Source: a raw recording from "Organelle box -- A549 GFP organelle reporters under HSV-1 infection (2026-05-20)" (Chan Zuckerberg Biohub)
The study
Live A549 human lung adenocarcinoma cells, each well carrying one GFP-tagged organelle marker, were left uninfected or given mCherry-tagged herpes simplex virus 1 (HSV-1) at MOI 3 and imaged on a spinning-disk confocal. The collection pairs organelle reporters with label-free, viral and nuclear channels.

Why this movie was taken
It is one of 15 infected fields of the LAMP1 well (B3); 9 uninfected fields (well A3) are the control. It was not chosen for what it shows and may be uneventful. Four panels show one field: top left, GFP-LAMP1 (lysosome marker), a maximum projection that may not span the cells' whole depth; top right, label-free phase reconstructed from brightfield, one plane; bottom left, viral mCherry, which fills infected cells, one plane; bottom right, Hoechst (DNA), one plane. There are 8 frames, at 0, 3, 6, 9, 12, 15, 18 and 21 h after virus was added; 0.349 µm per pixel. Fluorescence is reduced in size, with fixed contrast and gamma 0.7, and the brightest parts can saturate. Bleaching, drift and focus are uncorrected. Cells can move, divide or detach unseen between frames. Fields of one well may overlap and are not independent replicates.

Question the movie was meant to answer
Do the LAMP1 signal, cell shape, nuclei and viral mCherry signal change over 21 h after virus is added, and if so when and in which cells?

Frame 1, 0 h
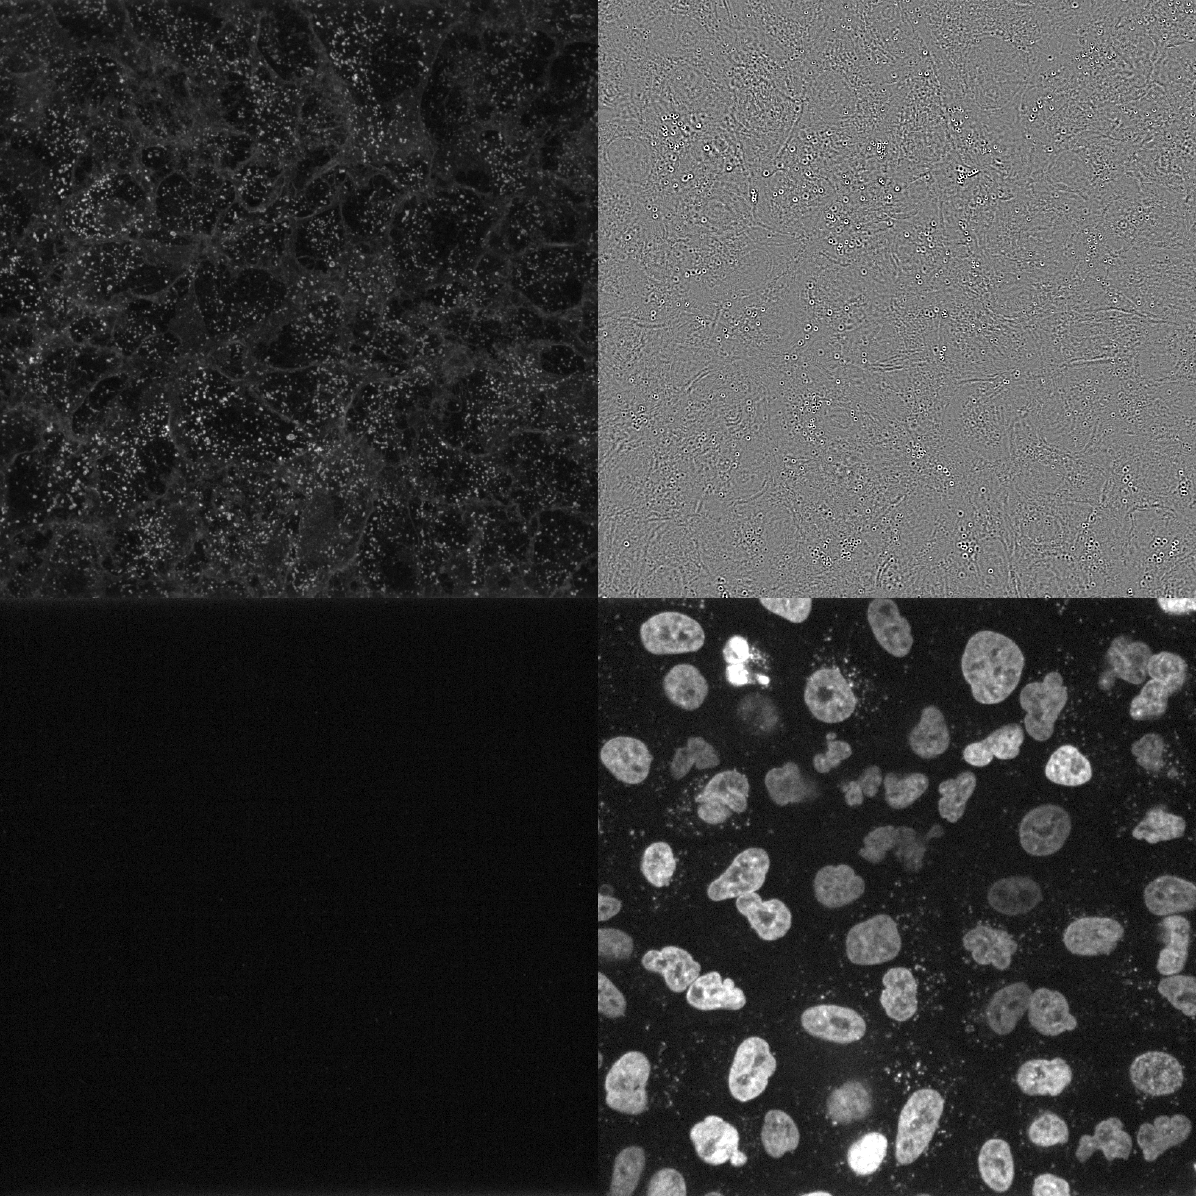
These A549 cells form a crowded, spread epithelial sheet in which each cell carries many lysosomes, acidic compartments that digest cargo from endocytosis and autophagy. LAMP1, a glycosylated protein of their limiting membrane, reports them as small puncta scattered through the cytoplasm around dark nuclear areas. Fainter LAMP1 along cell borders is probably the fraction that passes through, or is overexpressed onto, the plasma membrane.

The experiment asks how HSV-1 remodels this system. In other work, the virus delivers its DNA to the nucleus, expresses genes in a cascade, builds replication compartments that push host chromatin outward, and uses cytoplasmic membranes for envelopment. The mCherry reporter should show which cells reach viral expression, though not the moment of entry.

At 0 h no cell shows mCherry above background, as expected before viral protein has been made. Phase shows flat cells with refractile granules, probably lipid droplets or vesicles. Most nuclei have textured chromatin with dark gaps, many of them probably nucleoli, and many are lobed. Since virus has only just been added, that irregularity belongs to the starting population. One very bright, fragmented nucleus probably marks a cell already dying, so later isolated deaths need not be viral.

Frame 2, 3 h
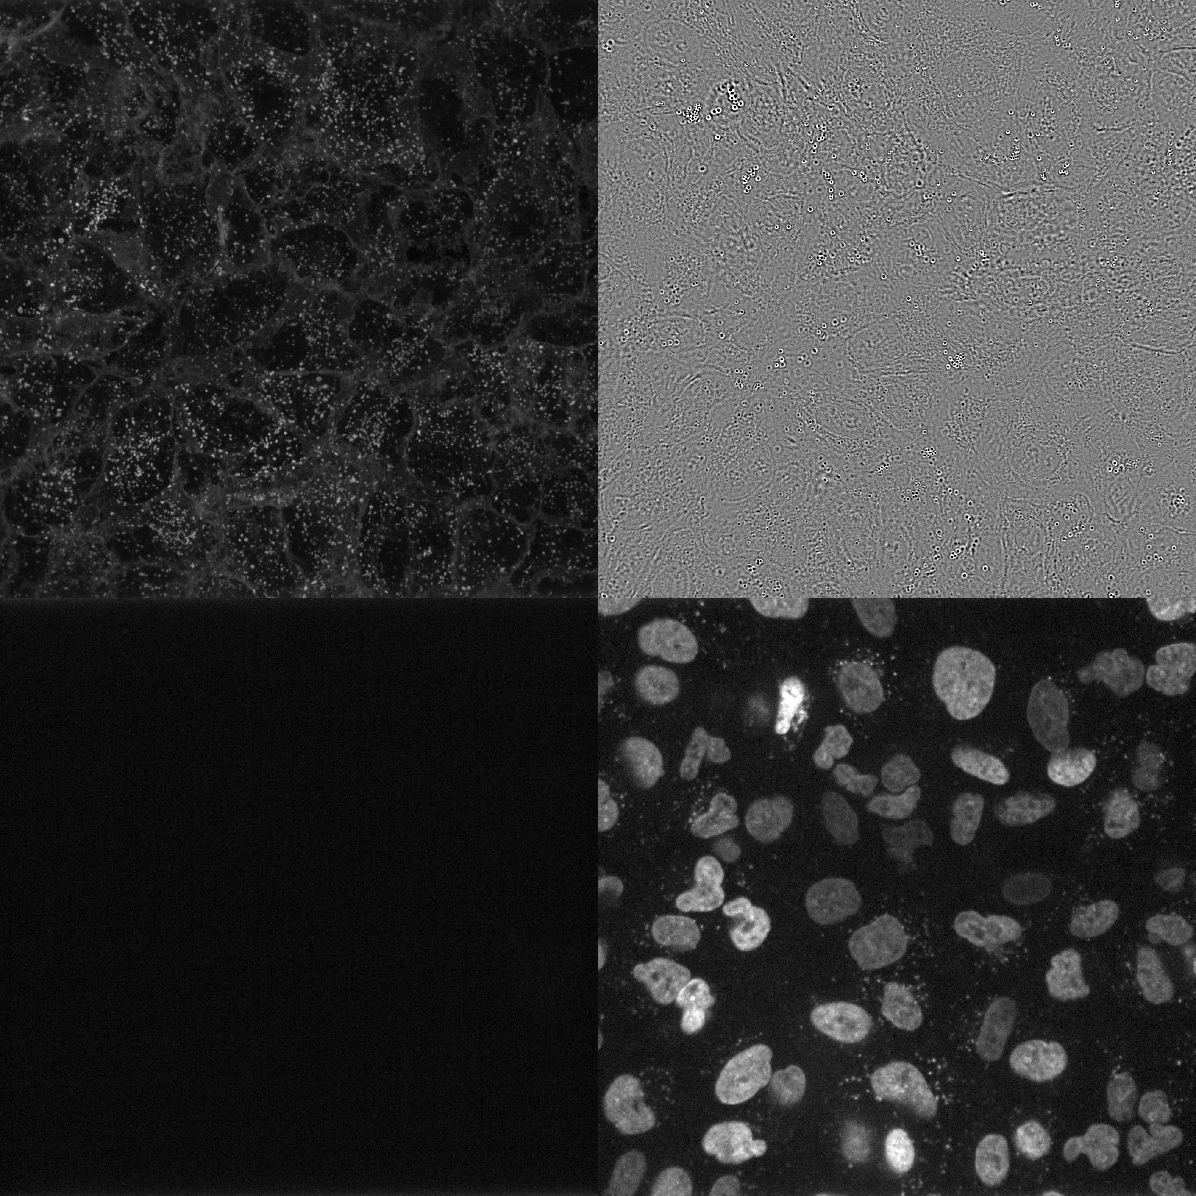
The infected A549 cells are still in a nearly silent part of infection. One cell near the field's right edge may carry a trace of mCherry, barely above background; no other cell does, so almost nowhere has reporter protein reached a detectable level. In other work a fluorescent HSV-1 reporter appears between about 100 and 300 min in most cells at a similar dose (PMC5671993), so infection may be under way unseen.

Lysosomes remain numerous, dispersed LAMP1 puncta around dark nuclear areas, with no collapse toward the nucleus. The cells stay spread and the sheet unbroken, and many nuclei have shifted or turned, so the sheet is still motile.

Chromatin looks dimmer and smoother in many nuclei, with less distinct nucleolar gaps. Hoechst falls by about a quarter here and by less than a tenth in two uninfected fields. Early chromatin remodelling is possible, but different starting density, focus, bleaching or dye redistribution could do the same, and no nucleus shows clear margination. Hoechst specks persist around some nuclei, perhaps dye held in acidic vesicles. The very bright nucleus, if the same one, is now a single elongated mass with specks beside it, still consistent with a dying cell.

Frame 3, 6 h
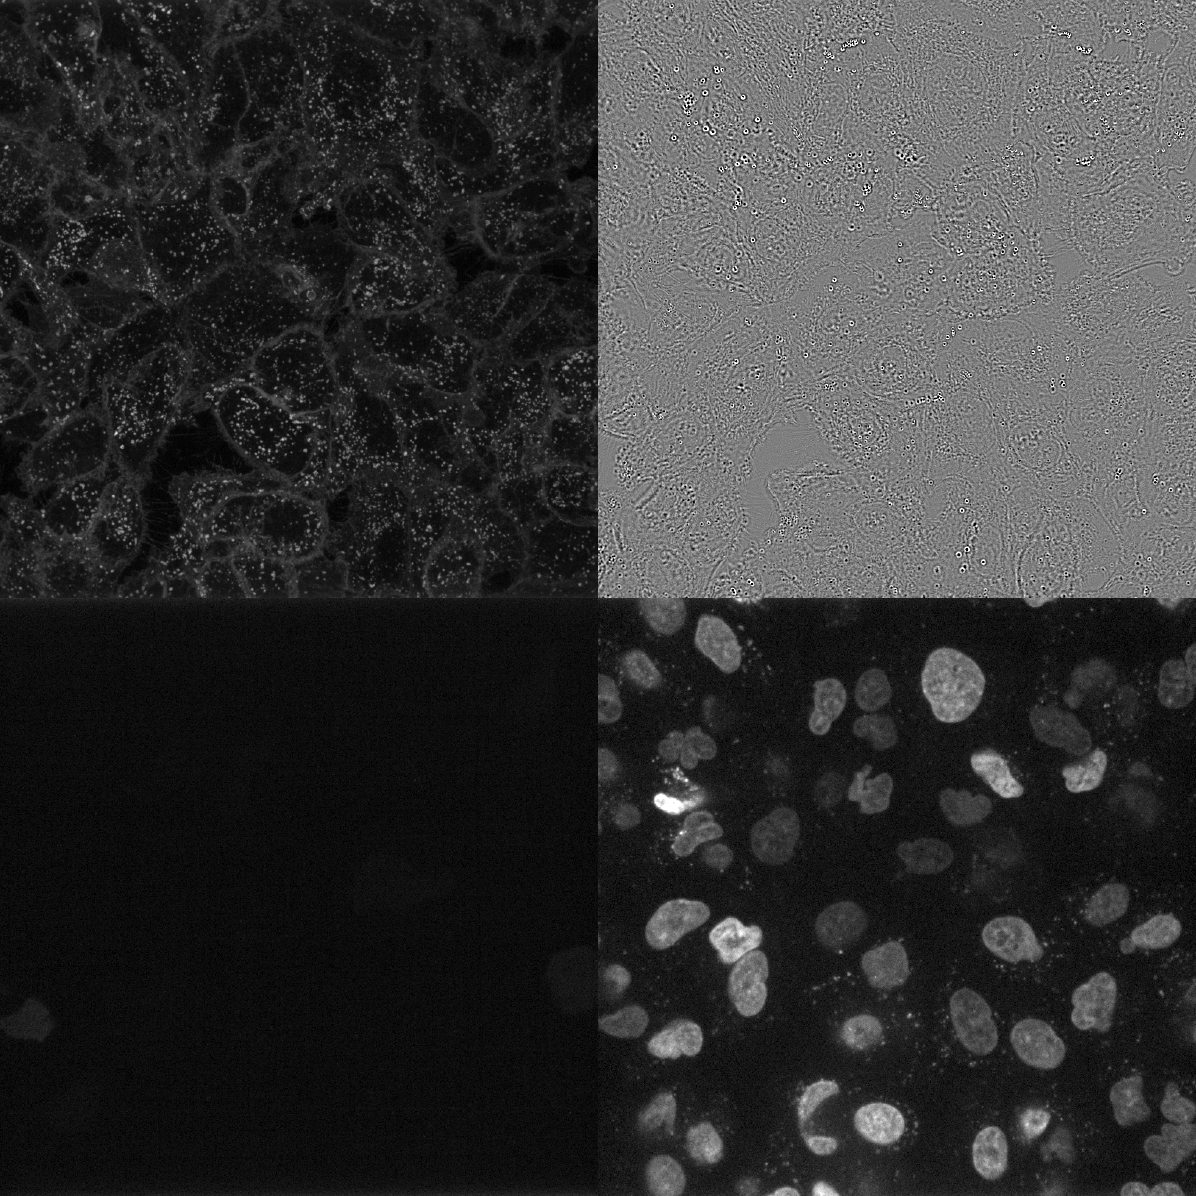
Viral gene expression has now become detectable: two cells at opposite edges of the field fill with weak mCherry, and at least three more, including one near the centre, are barely above background. HSV-1 is therefore producing reporter protein by 6 h, though unevenly. Cells without signal may be uninfected or simply below detection.

The epithelial sheet is beginning to pull apart. Cells have retracted, leaving small bare gaps, about 1% of the field, crossed by thin LAMP1-labelled processes, probably retraction fibres, and many cell margins are rounder and more sharply outlined. Uninfected fields move the other way over the same hours, spreading to close the gaps they started with, so incubation and imaging alone do not explain the opening; they began less crowded, however, so density is not matched. In other work HSV-1 disrupts actin and adhesion, but retraction here extends well beyond the mCherry-positive cells, so early infection below detection is the likelier explanation, still unproven.

Lysosomes remain punctate, crowded into the narrower cytoplasm of contracted cells without obvious loss. Several nuclei again show distinct dark gaps, weakening the suggestion of progressive chromatin smoothing at 3 h. One nucleus is now crescent-shaped, perhaps indented by a vacuole or neighbouring cell, rather than showing clear viral margination.

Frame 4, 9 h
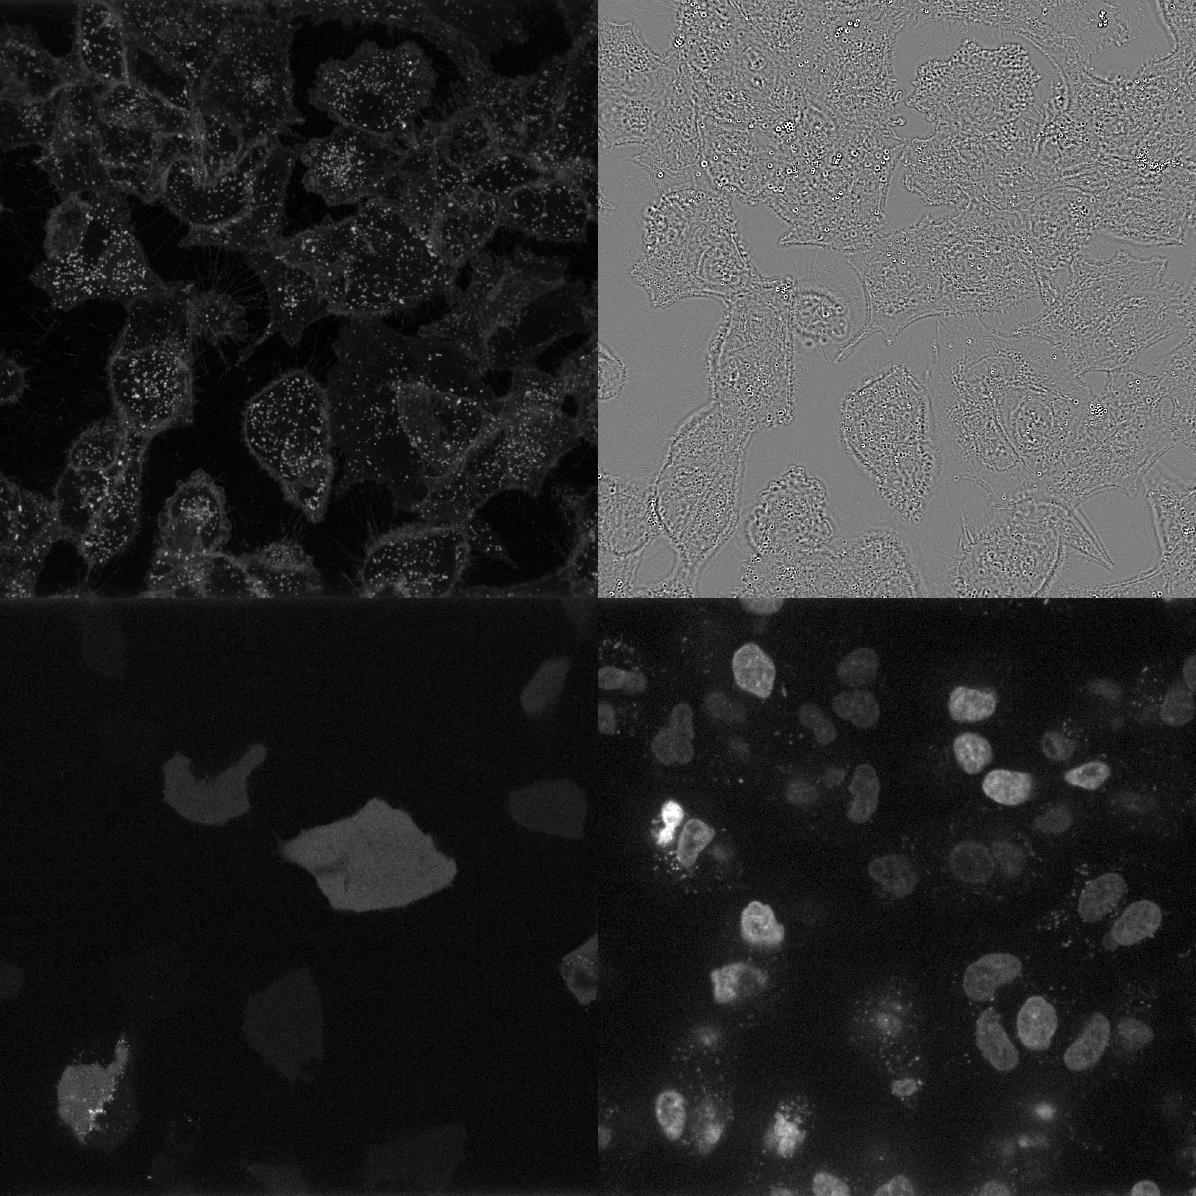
HSV-1 gene expression has spread across the population: about fifteen cells now show mCherry, from barely detectable to moderate, so infection is advancing at different rates in different cells. The reporter is fairly even through the brightest cell, as expected of a freely diffusing protein. One lower-field cell also holds bright mCherry puncta along its ragged contact with a dimmer neighbour, perhaps reporter in lysosomes, shed material or engulfed debris.

The sheet has broken into islands, with wide bare areas, nearly a fifth of the field, and LAMP1-labelled retraction fibres around shrunken cells. Uninfected fields are still closing their gaps at this time, so the opening belongs to the infected well. It does not track reporter level within the field: the brightest cell is still broadly spread, while a rounded cell nearby with radiating fibres shows no clear mCherry. Early infection below detection, lost neighbours or signals from infected cells remain possible.

Lysosomes stay punctate and abundant, even in the brightest cell, without consistent collapse or loss. That cell's two nuclei are dim, one with a faint brighter rim, which could be early chromatin displacement, but nuclei in unlabelled cells are also dim and focus varies as cells contract.

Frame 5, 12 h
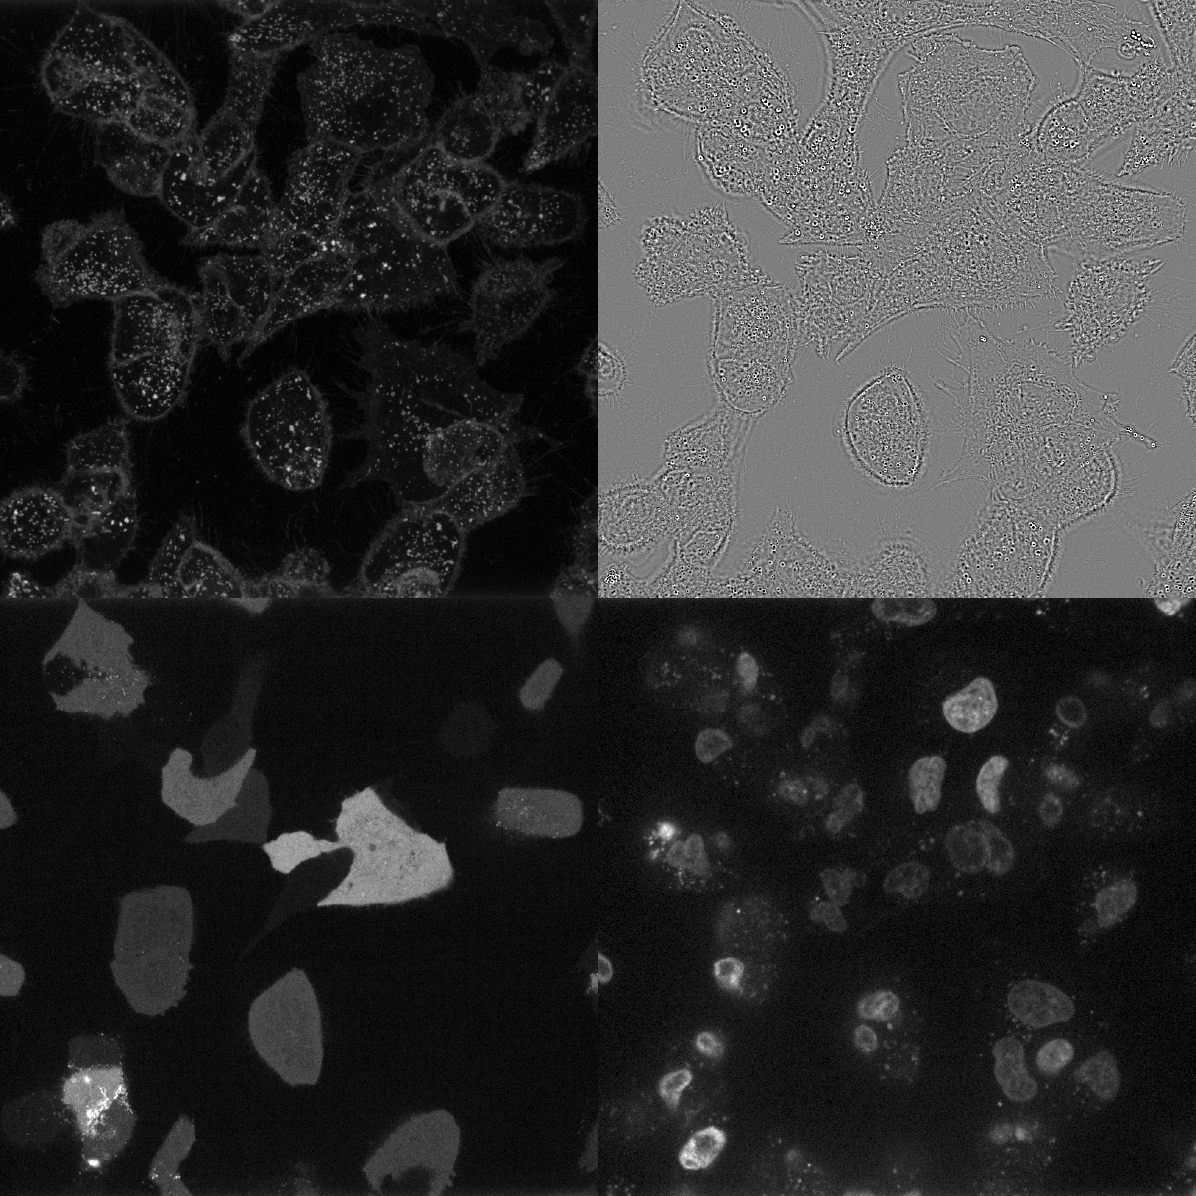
HSV-1 is now well into gene expression across much of the sheet: about twenty-five cells carry mCherry, and those already positive at 9 h have mostly brightened, so reporter is accumulating while other cells only now cross detection. The brightest cell has been pinched into two lobes around a weakly positive neighbour; a bridge and matching signal suggest one cell, and small spots there exclude the reporter, probably vesicles.

Nuclei now give the clearest viral correlate. Several mCherry-positive cells, including the isolated oval cell and those along the left, have nuclei with a Hoechst rim and dark interior, as expected if replication compartments push chromatin outward (PMC6832731). The mCherry-negative group at lower right keeps evenly textured nuclei. This strengthens the tentative rim seen at 9 h. Nuclear sections have also shrunk to roughly half their starting area, whereas uninfected nuclei stay near 200 µm²; rounding cells change where a single plane cuts the nucleus, which limits both readings.

Lysosomes persist. Some infected cells hold larger, brighter LAMP1 puncta than the fine ones in a spread, negative cell near the top, perhaps through clustering or enlargement, though rounding stacks puncta in projection.

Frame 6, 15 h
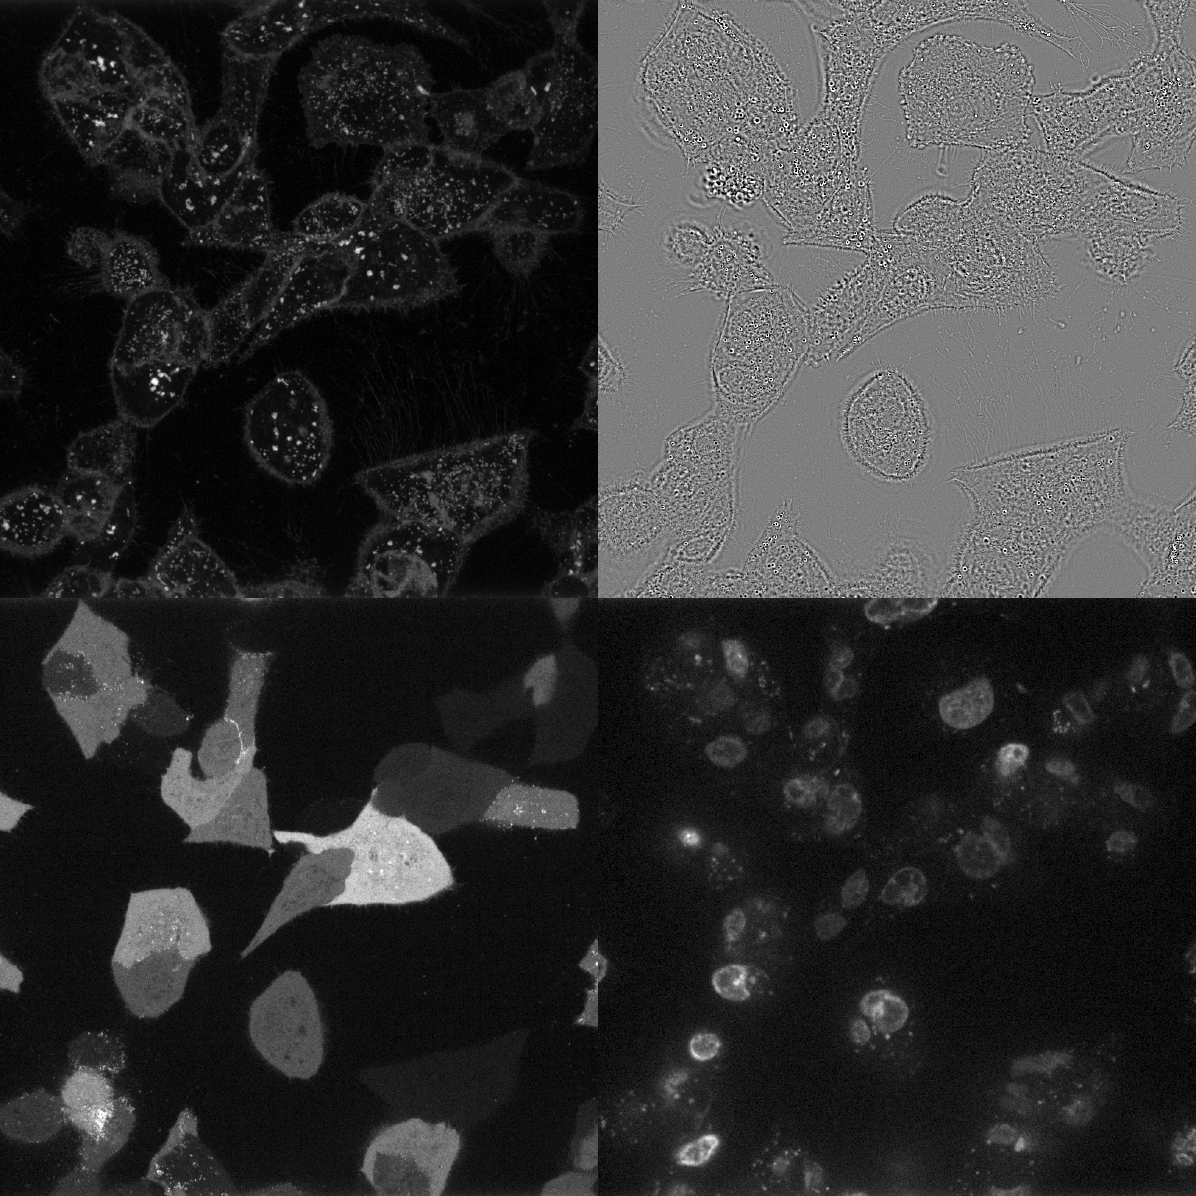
HSV-1 expression is now reaching late-responding cells. The retracting lower-right group, negative at 12 h, carries weak mCherry, as does a cell above the brightest one, while earlier positives mostly brighten. The lower-right signal is nearly even across an outline holding about three nuclei, so this may be a multinucleate cell or close neighbours at one stage. The left-hand pair now separates into two cells with unequal reporter. The brightest cell has drawn its side lobe into a thin process, supporting one cell. Reporter puncta now dot several cells, and a bright line follows one cell border. Their overlap with LAMP1 is only slightly above chance, so most are probably not lysosomal; engulfed material or virus-associated material at contacts fits better.

Lysosomal remodelling is clearer: the isolated oval cell holds about half as many LAMP1 bodies as at 9 h, and the dimmer member of the left-hand pair gathers its own into a few large ones, suggesting fusion, clustering or loss of small lysosomes. The spread, mCherry-negative cell near the top keeps fine puncta and a textured nucleus, while rimmed nuclei persist among positive cells.

Retraction continues, leaving long LAMP1-labelled fibres above the lower-right cells. One left-hand cell without clear mCherry shrinks into rounded lobes. The compact, bright DNA beside it has been there since 6 h and is probably the dying nucleus present from the start, so it is no sign of new death. Another region blebs.

